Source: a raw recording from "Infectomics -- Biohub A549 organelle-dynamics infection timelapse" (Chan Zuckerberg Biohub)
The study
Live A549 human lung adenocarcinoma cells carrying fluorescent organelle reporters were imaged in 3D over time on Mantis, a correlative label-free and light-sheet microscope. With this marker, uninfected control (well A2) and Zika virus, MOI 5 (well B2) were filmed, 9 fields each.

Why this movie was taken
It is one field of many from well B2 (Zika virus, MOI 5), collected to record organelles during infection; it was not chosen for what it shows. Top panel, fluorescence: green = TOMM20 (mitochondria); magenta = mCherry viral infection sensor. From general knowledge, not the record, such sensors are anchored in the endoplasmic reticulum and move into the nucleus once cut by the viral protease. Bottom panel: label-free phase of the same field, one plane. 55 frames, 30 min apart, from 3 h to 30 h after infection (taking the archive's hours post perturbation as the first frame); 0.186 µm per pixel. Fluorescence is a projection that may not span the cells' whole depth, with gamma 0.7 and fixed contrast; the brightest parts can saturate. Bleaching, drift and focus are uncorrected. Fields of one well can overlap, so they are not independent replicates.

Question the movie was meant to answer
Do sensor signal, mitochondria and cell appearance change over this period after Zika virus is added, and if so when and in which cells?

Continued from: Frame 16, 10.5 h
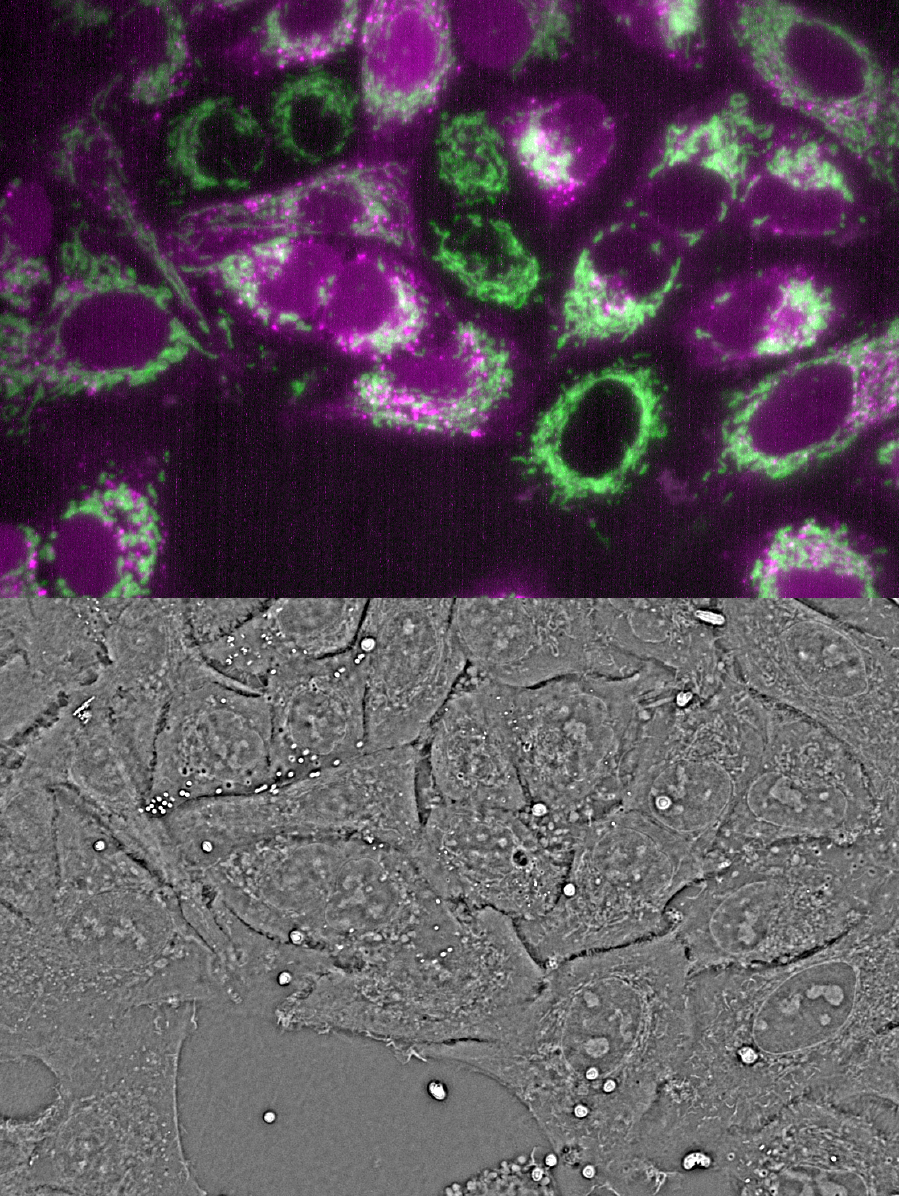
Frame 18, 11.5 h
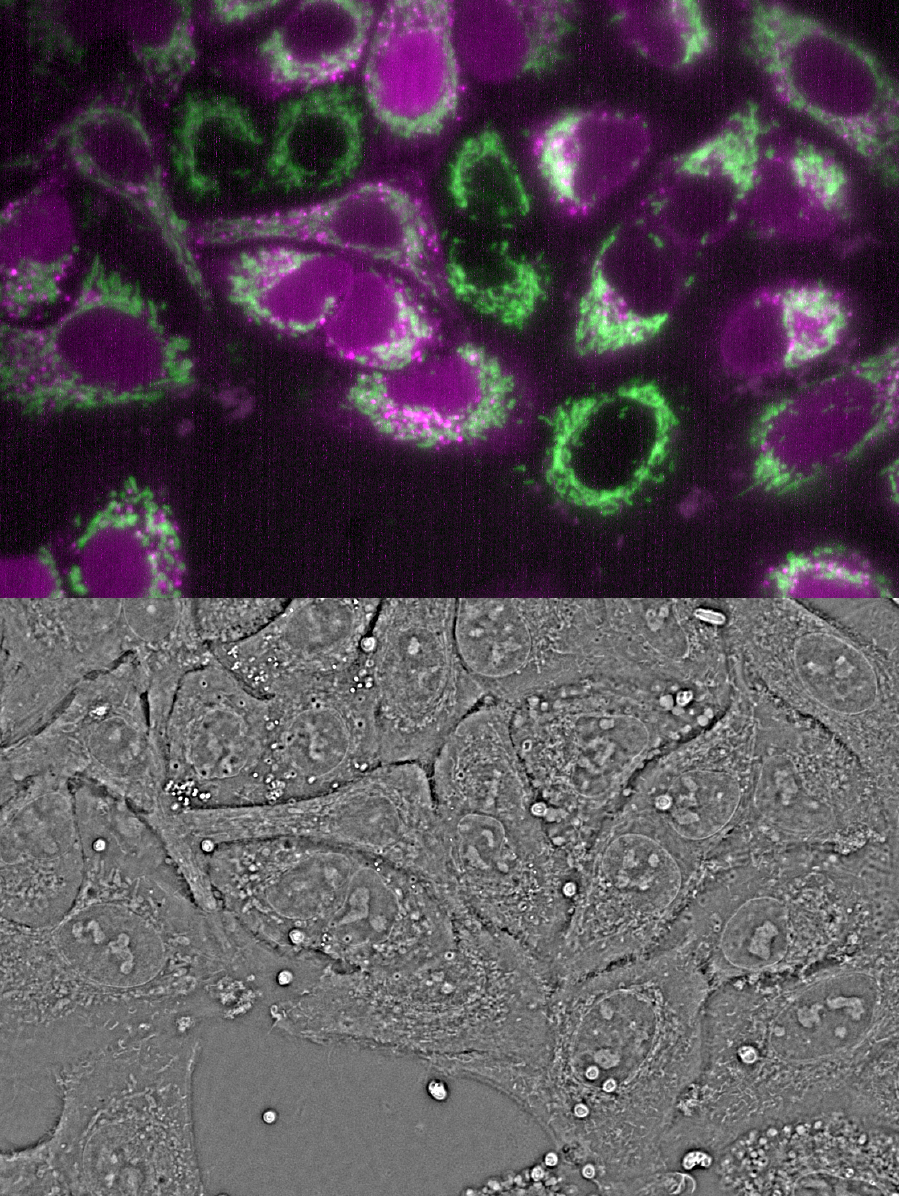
Sensor release continues in the same cells. The top-edge nucleus is now about 2.3 times its starting level and exceeds the sensor over its mitochondria, which falls, as expected if mCherry is freed from the ER and imported. The gap-border cell's nucleus also passes twice its baseline, though bright sensor puncta remain in its cytoplasm, and the joined pair's nuclei are rising. The whole field dims slightly between 10.5 and 11.5 h, so focus or illumination would lower these nuclei rather than raise them. Cleavage by NS2B-NS3 is the likely reading. The top-edge cell's mitochondria remain a network and it stays attached.

The sensor-poor daughters born near 10 h move their mitochondria to opposite outer poles, leaving little between their nuclei. This probably follows centrosome and microtubule repositioning after division, and supports reading the similar touching pair to their right as sisters.

The tapered cell's broadening reverses: it draws into a thin tail packed with long mitochondria. The sensor-bearing cell right of the daughters becomes knobbly along its edge in phase, perhaps from retraction or blebbing.

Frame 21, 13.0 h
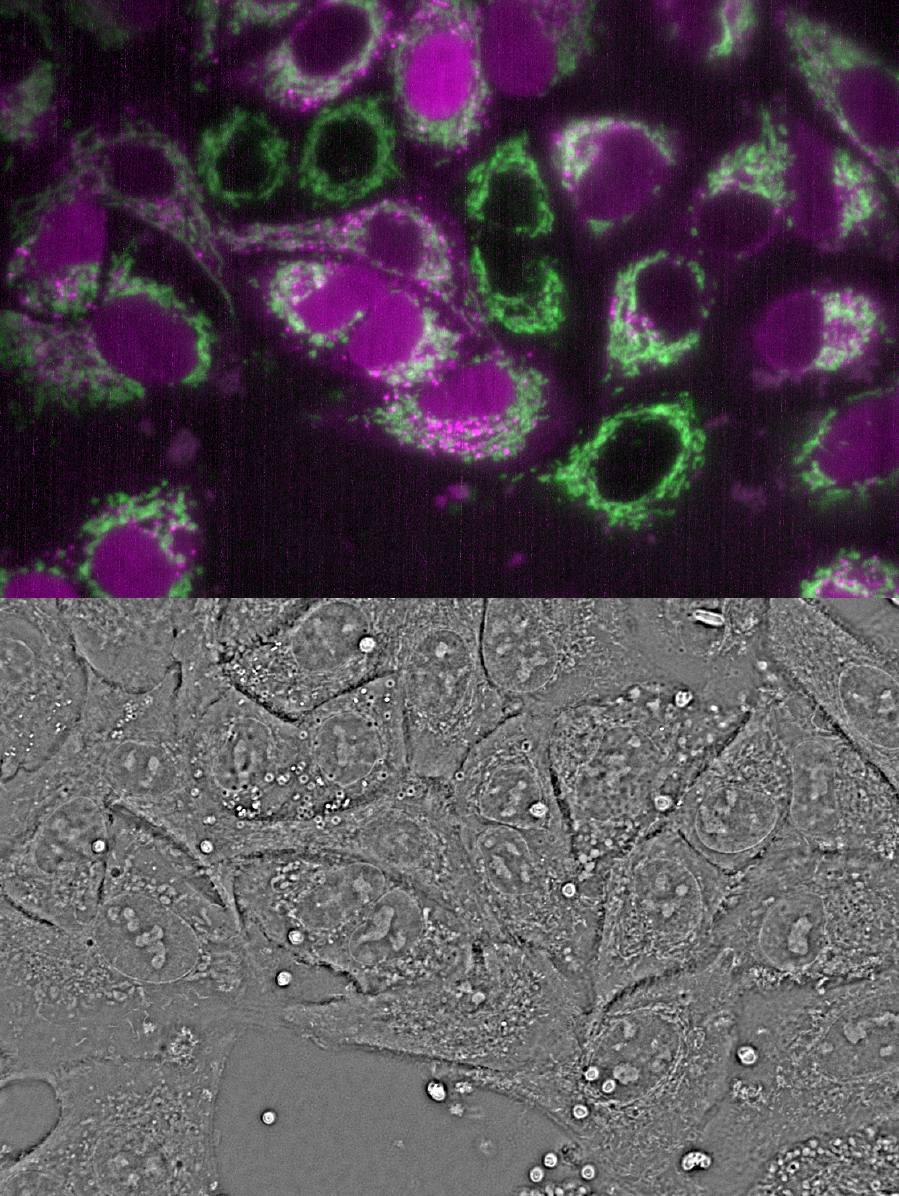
Nuclear sensor keeps climbing, and the top-edge cell is no longer alone. Its nucleus reaches about 2.7 times its starting level by 13 h while the sensor around its mitochondria falls to about three quarters. The gap-border cell and the lower-left cell each hold roughly twice their early nuclear signal, the joined pair's nuclei are clearly up, and the large left and right-hand cells are beginning to rise, although the field as a whole dims. The tapered cell and the sensor-bearing cell right of the young daughters stay low. NS2B-NS3 cleavage, starting at different times in different cells, is the likely explanation. The top-edge cell's mitochondria remain networked.

The knobbly cell contracts and blebs strongly from 12 to 12.5 h while its mitochondria and nucleus blur, probably because it thickens out of focus. By 13 h it carries fewer blebs and its mitochondria curve over its nucleus instead of packing to one side. Actomyosin contraction could explain this partial recovery; its nucleus shows no clear sensor gain.

Below it, the presumed sisters with polar mitochondria separate: their nuclei move apart, and the lower cell's mitochondria wrap its nucleus, consistent with renewed crawling and microtubule reorganization.

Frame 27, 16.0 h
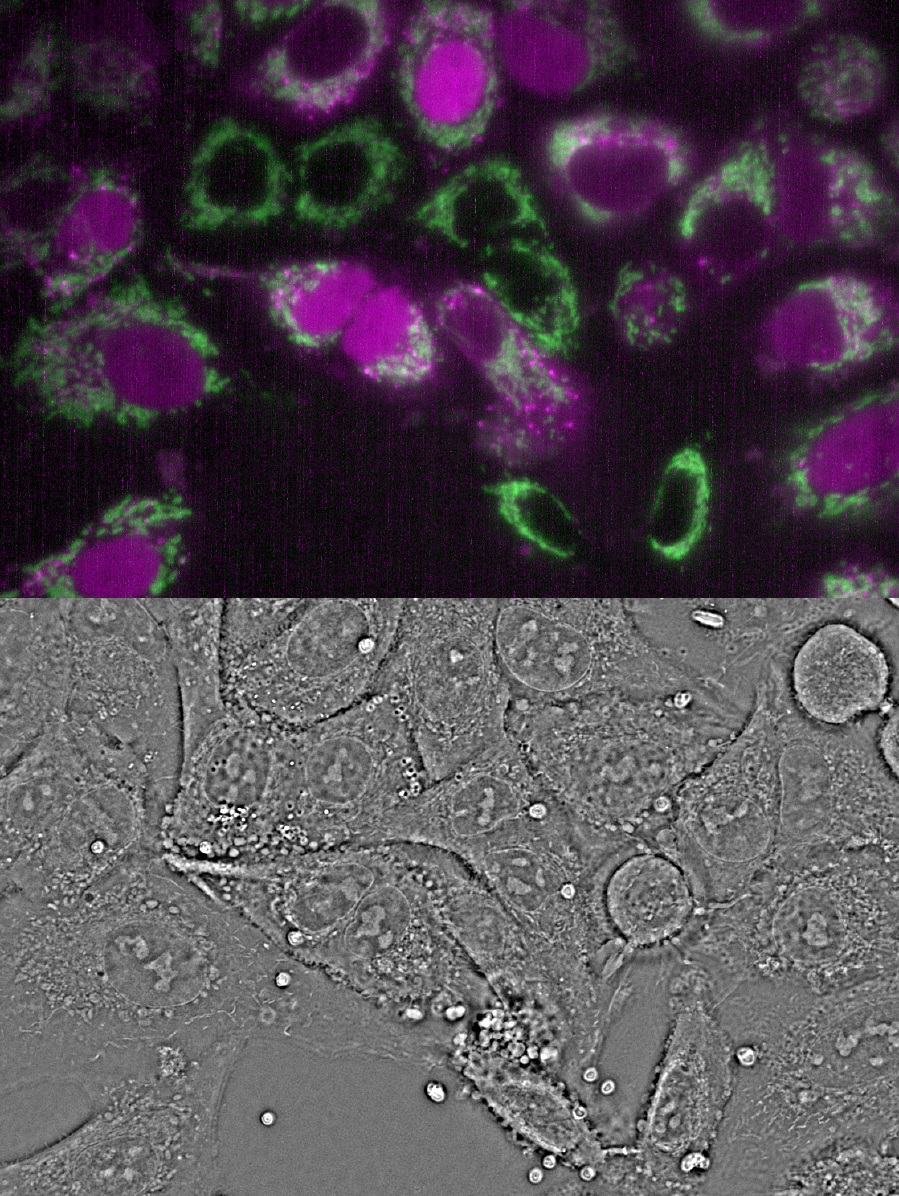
The sheet loses its first cell while others keep entering division. The sensor-bearing cell bordering the gap is still spread at 14.5 h, though drawing in. By 15 h it collapses into a cluster of blebs, its nucleus no longer distinct, and it stays shrunken through 16 h. This looks like apoptosis, with caspase-driven actomyosin contraction probably producing the blebs. Its nuclear sensor had risen from about 8.5 h to more than twice its early level, so it died about 6 h after release began, consistent with a Zika-linked death. The tapered cell, whose own nucleus stays distinct and low in sensor, lengthens into the vacated space and then moves its nucleus after its mitochondria.

The sensor-poor cell beside the gap rounds by 15 h and has two daughters by 15.5 h. The cell above it rounds at 15.5 h with scattered, fragmented mitochondria, probably in mitosis but undivided at 16 h. An upper-right cell rounds at 15.5 h and by 16 h is joined to a second rounded body at the field edge, most likely its sister.

The top-edge nucleus brightens further, and both nuclei of the joined pair reach more than twice their early level, passing the sensor over their mitochondria.

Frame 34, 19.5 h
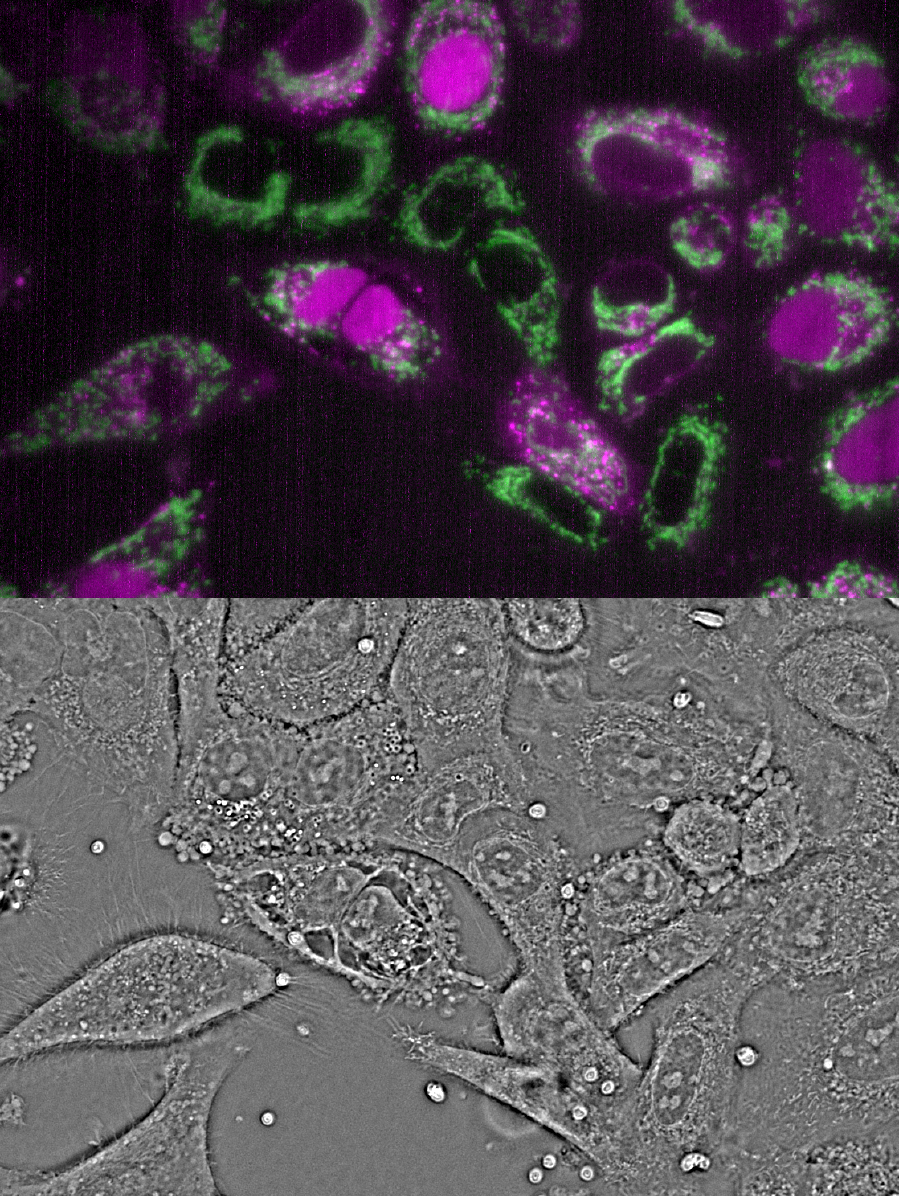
Several cells with nuclear sensor now change shape, and one probably dies. The joined pair's nuclei reach about three times their early sensor level, large irregular voids open beside both from about 18.5 h and persist through 19.5 h, and the mitochondria look more granular. Extensive ER-derived vacuoles are known in other Zika-infected cells [PMC6971992]; crowding or retraction could also open such spaces. A left-edge cell, its nucleus already brighter than its cytoplasm, blebs at 18.5 h and by 19.5 h has pulled away, leaving retraction fibres. The top-edge nucleus stays bright without comparable voids, and the large right-hand cell and the smaller one above it show rising nuclear sensor too.

Cell division continues: the round cell above the gap splits by 16.5 h and its daughters respread by 18 h, while its upper-right neighbour rounds at 18.5 h and becomes two blebbing daughters by 19.5 h. The large cell at left, its nuclear sensor already doubled, contracts onto retraction fibres and loses its nuclear boundary from 19 h, probably envelope breakdown before mitosis. A cell beside the top-edge one rounds at 19 h with scattered mitochondria, probably for the same reason.

The dead gap cell's blebs are gone from view after 16.5 h as the tapered cell moves over that site.

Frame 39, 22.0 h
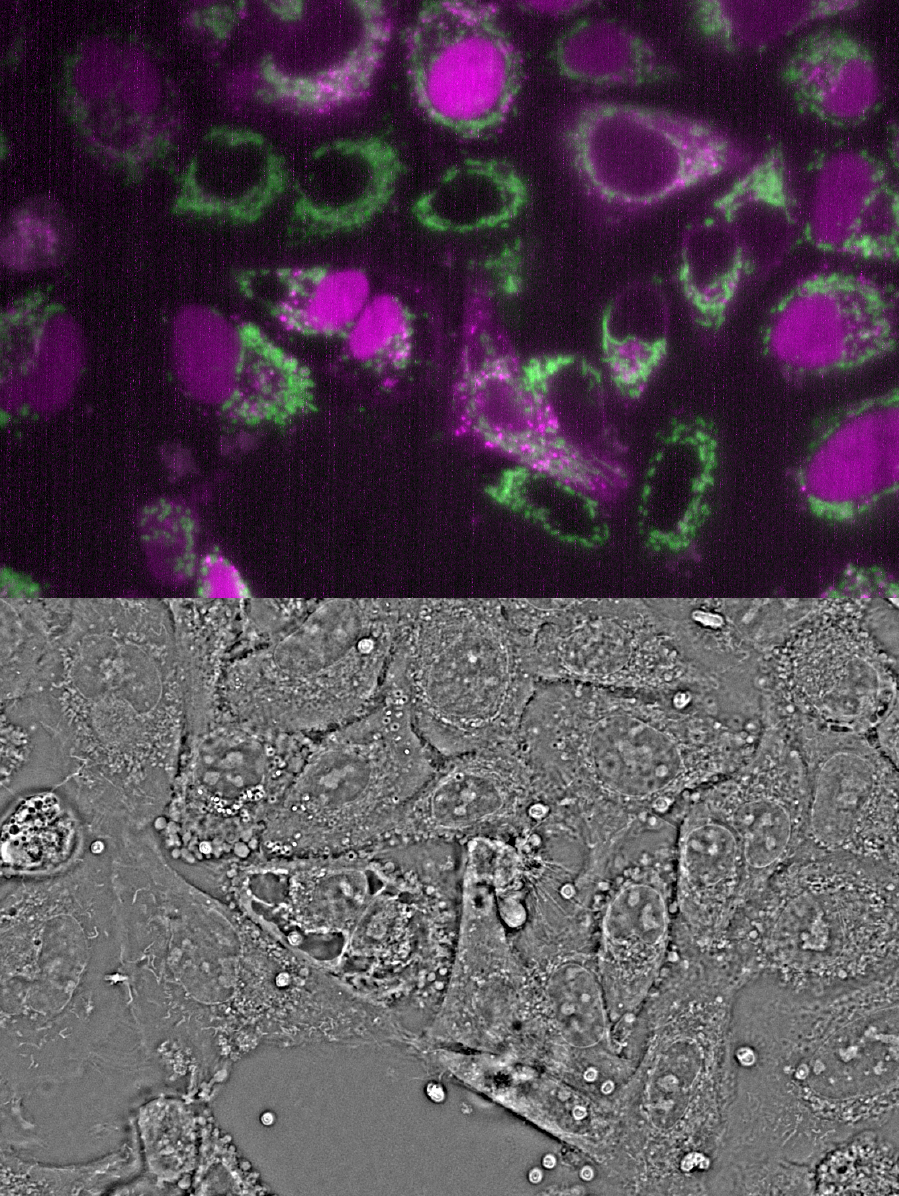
The sheet now combines successful division with cell death. The large left cell was in mitosis: it splits by 20 h, and by 20.5 h its daughters are respreading with sensor-filled nuclei and mitochondria moving toward the outer poles. The mother's nucleus already held about twice its early sensor before rounding, so re-import of sensor already released probably contributes. The rounded cell beside the top-edge one respreads by 20.5 h with a small sensor-filled nucleus, most likely as a daughter. The blebbing upper-right daughters also respread.

The joined pair keeps bright nuclei and sharply bounded voids, while its granular mitochondria gather beside the nuclei. Hours of persistence favour lasting damage, though retraction of the cell edges could also leave such spaces. The left-edge cell has become a rounded, void-filled body with diffuse sensor and almost no distinct TOMM20, so it is probably dead or dying.

The sensor-poor cell beside the pair detaches abruptly: its mitochondria scatter at 21.5 h, then it shrinks into bright blebs by 22 h. Apoptosis is likely, but mitotic rounding is possible. A bottom-edge cell's nucleus brightens as the cell contracts, so thickening could contribute there.

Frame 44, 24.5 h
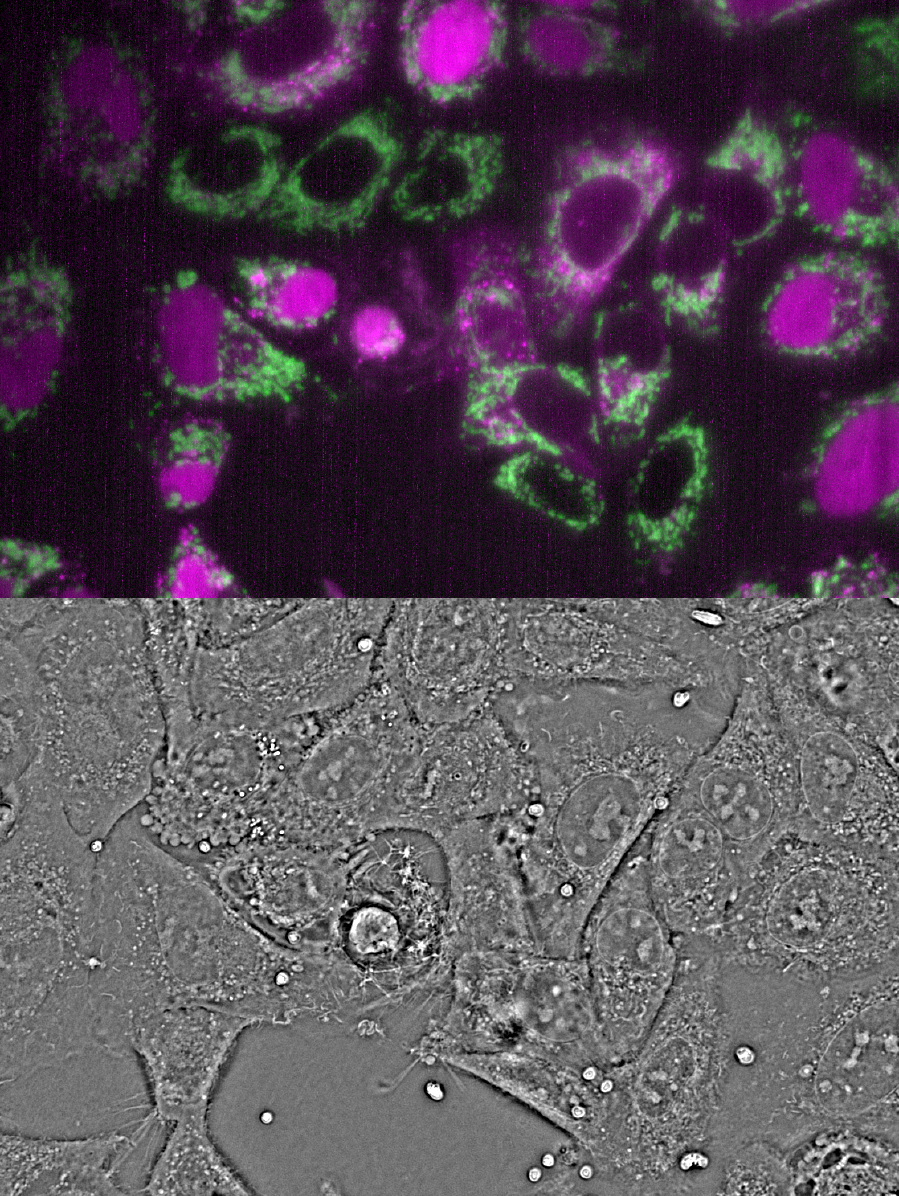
Three cells now die or are dying. The right-hand member of the joined pair contracts alone from 22.5 h, its nucleus blurring and its mitochondria losing their network, and by 24.5 h it is a small, sensor-filled sphere with almost no distinct TOMM20, surrounded by remnant strands. Its partner stays attached, with a bright nucleus and mitochondria, and its voids shrink. Nuclear sensor had been rising in the lost cell for some 12 h, so strong release plus vacuolation before collapse fits a Zika-linked death, but neither identifies the death pathway.

The sensor-poor bleb cluster peaks by 23 h and then shrinks away without forming daughters, favouring apoptosis over mitosis. The tapered cell withdraws its tail and shifts its nucleus toward that vacated space.

The upper-right cell left by the 16 h division contracts and blebs from 23 h. By 24 h it is a void-filled body with sensor but almost no distinct TOMM20, and by 24.5 h it has lifted from focus, so this is probably death. At the lower left, a narrowing cell's nucleus brightens at 23 h and stays bright; release is plausible, but thickening may contribute. The top-edge nucleus also stays bright, its mitochondria still surrounding it.

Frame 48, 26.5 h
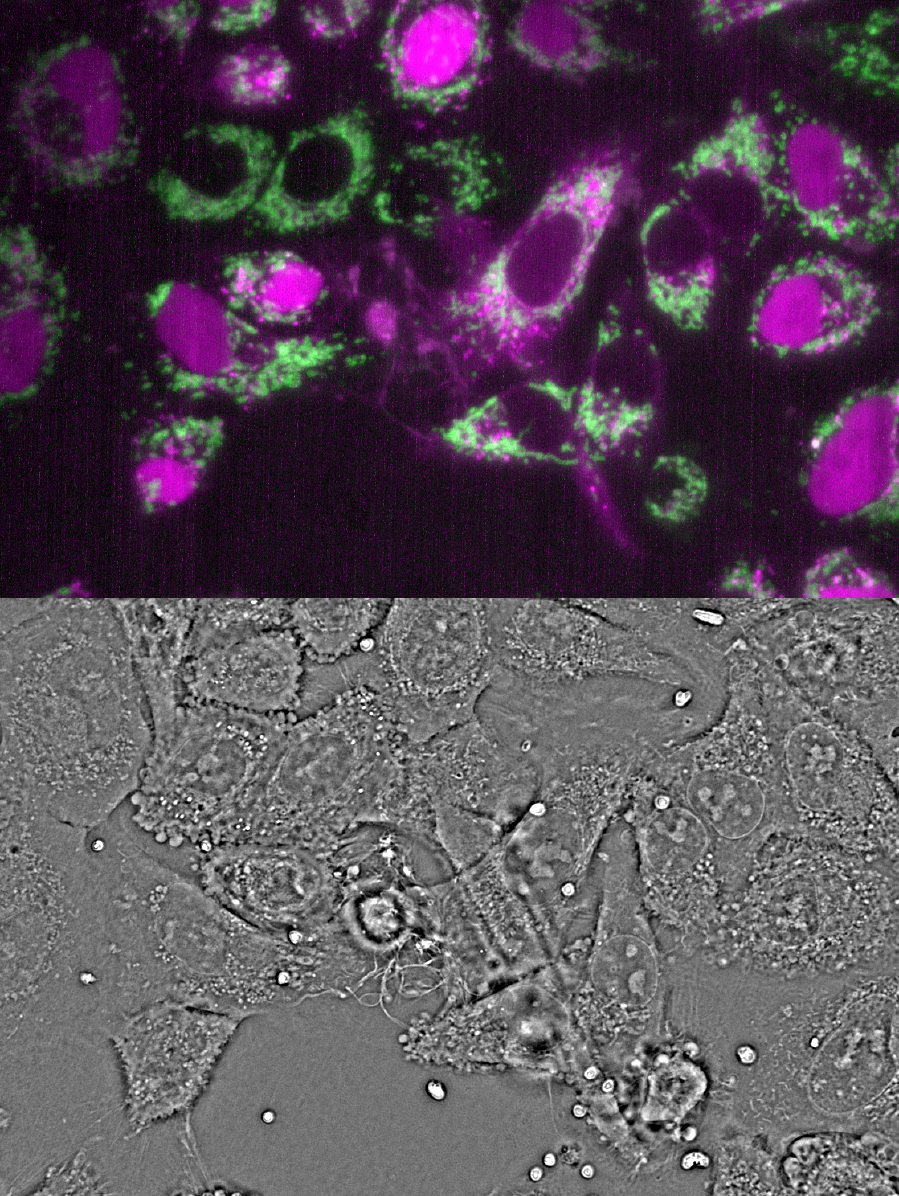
Injury spreads among these cells, sensor-poor ones included, while another cell still divides. The lower sensor-poor cell on the gap border is intact at 25 h and collapses into blebs with scattered mitochondria by 25.5 h, probably apoptosis. Its neighbour shrinks into a small blebbing body with a reduced mitochondrial ring by 26.5 h; death is likelier than mitosis, but unsettled. Neither can report infection through the sensor.

The upper-left sensor-bearing cell enters mitosis rather than dying. At 25.5 h its nuclear boundary is gone and its mitochondria are short scattered pieces, at 26 h it is a bent dumbbell, and by 26.5 h two separate bodies lie there. Its nucleus had stayed low in sensor, so a cell without visible release can still cycle this late.

The sphere left by the collapsed pair member dims to about half between 25 and 26 h and partly recovers by 26.5 h, so focus or rotation explains this better than leakage; its partner stays attached with a bright nucleus. The tapered cell remains motile, sending a thin process past the dying cell. The top-edge, lower-left and right-hand nuclei stay bright, and these cells remain attached. Both markers brighten across the field near 25 h, so small rises then are not release.

